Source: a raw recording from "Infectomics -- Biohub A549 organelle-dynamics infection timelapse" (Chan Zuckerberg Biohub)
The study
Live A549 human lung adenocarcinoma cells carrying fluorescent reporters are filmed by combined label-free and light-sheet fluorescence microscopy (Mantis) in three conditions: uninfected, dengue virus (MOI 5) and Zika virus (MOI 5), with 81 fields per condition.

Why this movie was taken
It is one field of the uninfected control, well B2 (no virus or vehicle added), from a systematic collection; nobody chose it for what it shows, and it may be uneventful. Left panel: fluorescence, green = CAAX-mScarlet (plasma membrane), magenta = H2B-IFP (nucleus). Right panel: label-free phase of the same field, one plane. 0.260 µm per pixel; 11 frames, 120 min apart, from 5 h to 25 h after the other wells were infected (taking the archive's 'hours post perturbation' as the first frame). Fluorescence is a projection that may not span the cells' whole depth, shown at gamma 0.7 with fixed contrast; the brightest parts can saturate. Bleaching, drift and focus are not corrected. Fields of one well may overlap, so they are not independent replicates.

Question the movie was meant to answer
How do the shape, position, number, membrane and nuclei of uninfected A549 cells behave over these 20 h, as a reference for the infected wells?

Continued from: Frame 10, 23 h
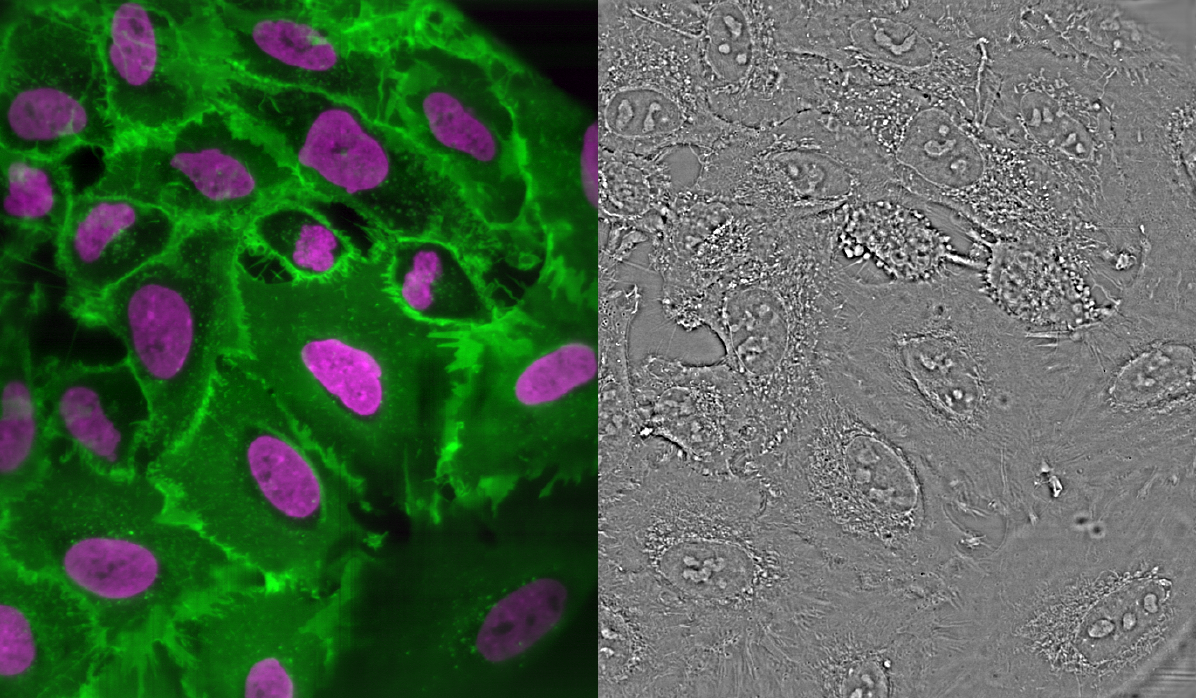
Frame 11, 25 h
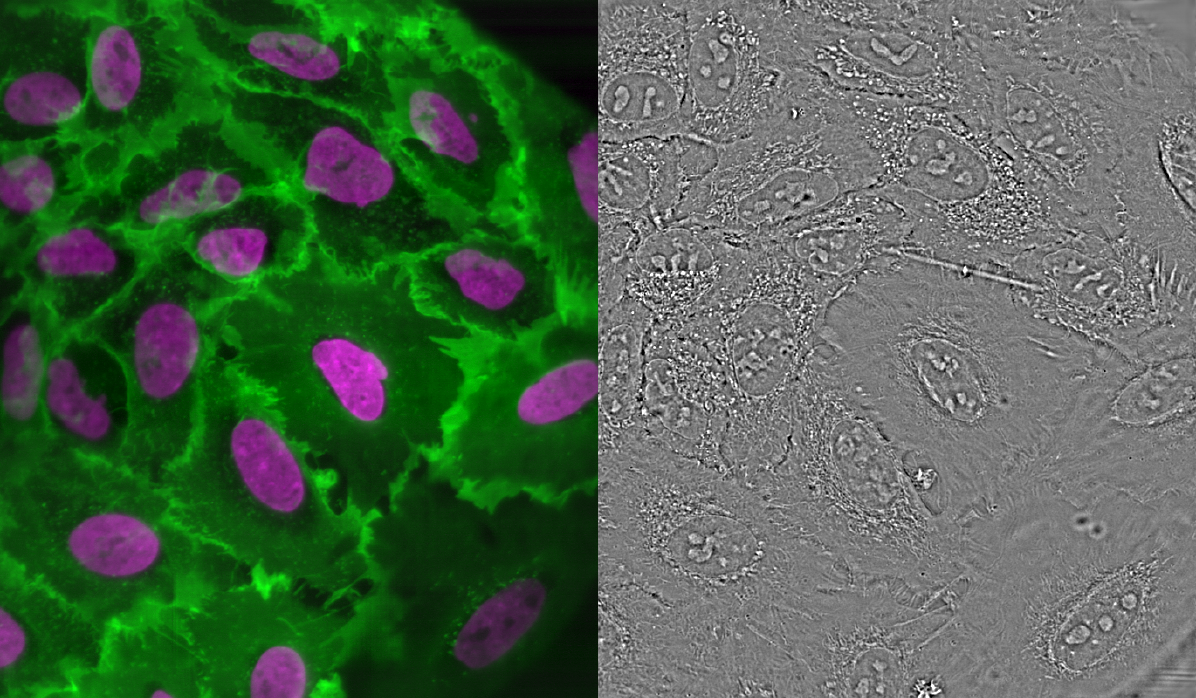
The two daughters of the chain cell have respread and moved apart as early G1 cells, which strengthens the 23 h reading of division. Their nuclei have separated from about 29 to 66 µm. The lumpy, dense chromatin has expanded into larger, smoother nuclei, from about 120 to about 200 µm² each, although the left one is still angular, and phase now resolves nucleoli in both, as expected when rRNA transcription resumes. A straight strand about 41 µm long runs between them in phase, with a small dense spot midway. It is probably the intercellular bridge stretched taut by their opposed crawling, the spot perhaps its midbody. CAAX shows no separate line along it, so it probably lies above the projected depth, which fits a bridge over a neighbour better than a fibre on the substrate. In one untreated HeLa example the bridge was cut 55 min after it formed (PMC10390626), so this one may be late; abscission is unproven.

The two left-hand daughter pairs stay close, about 22 and 16 µm apart, and their nuclei have also enlarged. One of them is deeply indented, deeper than at 23 h, perhaps by crowding or cytoskeletal force on a nucleus that has just reassembled. The gaps around all three pairs have closed as cells spread back, leaving only small slits. No cell is clearly dying, so this uninfected baseline ends as a denser, still mobile sheet in which gaps come and go.

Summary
Without virus, these A549 cells went from a loose chain around open substrate at 5 h to a nearly continuous, still mobile sheet at 25 h. Spreading, crawling and contact remodelling, probably driven by actin protrusion, adhesion turnover and actomyosin pulling, closed the space: bare substrate fell from about 40% of the field at 5 h to about 7% at 17 h and 1–2% from 21 h. Between 9 and 15 h, cells let go of neighbours, left long CAAX-positive tethers and moved quickly. One nucleus shifted about 45 µm in 2 h, twice running, if I identified it correctly. Small gaps reopened elsewhere, so closure was reversible.

Division added cells. Two rounded bodies with separate H2B patches at 5 h had respread as two cells by 7 h, a sphere ringed by fibres at 17 h had probably become two cells by 19 h, and between 21 and 23 h three cells divided: the chain cell and two in the left-hand group. Each of these last three left two small nuclei with roughly half its H2B. Some nuclei were indented or lobed and later smoother; another stayed bilobed from 5 to 21 h and then divided. Visible nuclei rose from about 13 to about 21. The 21–23 h divisions account for three of the eight and the 17–19 h division probably for one more; the rest came mainly by immigration.

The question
The movie answers this partly. It clearly shows that uninfected cells change shape and position, fill space, divide, and keep spread membranes and uncondensed nuclei with nucleoli (5, 11, 15, 21, 25 h). Retraction fibres, temporary gaps, rounding and lobed nuclei therefore occur without virus and are not specific signs of infection. Division is best supported at 21–25 h, but no metaphase or anaphase was caught. No death was clear, although detached debris leaves it possible. A reliable proliferation rate is not available: cells crossed the field edges, the events are few, and 2 h gaps make tracks uncertain. CAAX alone would also underestimate coverage, because phase shows thin cells where its signal is faint. One field cannot represent the whole condition.

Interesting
1. One broad, flat cell's nucleus had a side lobe at 5 h, several lobes at 15 h and a smoother outline at 21 h. Changing cytoskeletal load or a compliant lamina could explain this. I am confident that the shape changed and, because its H2B stayed the brightest or second brightest in the field in every frame, that it was one nucleus; I am less sure of the cause. Minute-scale 3D imaging with lamin and actin reporters, with and without myosin inhibition, would test it.

2. The strand between the chain cell's daughters, about 41 µm long with a dense spot midway at 25 h, could be a late bridge stretched by migration, meaning that respreading precedes abscission. It shows in phase but not as a separate CAAX line, so it probably lies above the projected depth. I am moderately sure. Frequent imaging with tubulin and a midbody marker such as CEP55 could separate it from a retraction fibre.

3. CAAX signal covers parts of several nuclei (15, 21, 25 h), perhaps because neighbours' lamellae climb over or under them, suggesting incomplete contact inhibition. Folding of a cell's own membrane could look the same, so my confidence is low to moderate. Mixing cells with two membrane colours and imaging full-depth stacks, with E-cadherin staining, would test it.

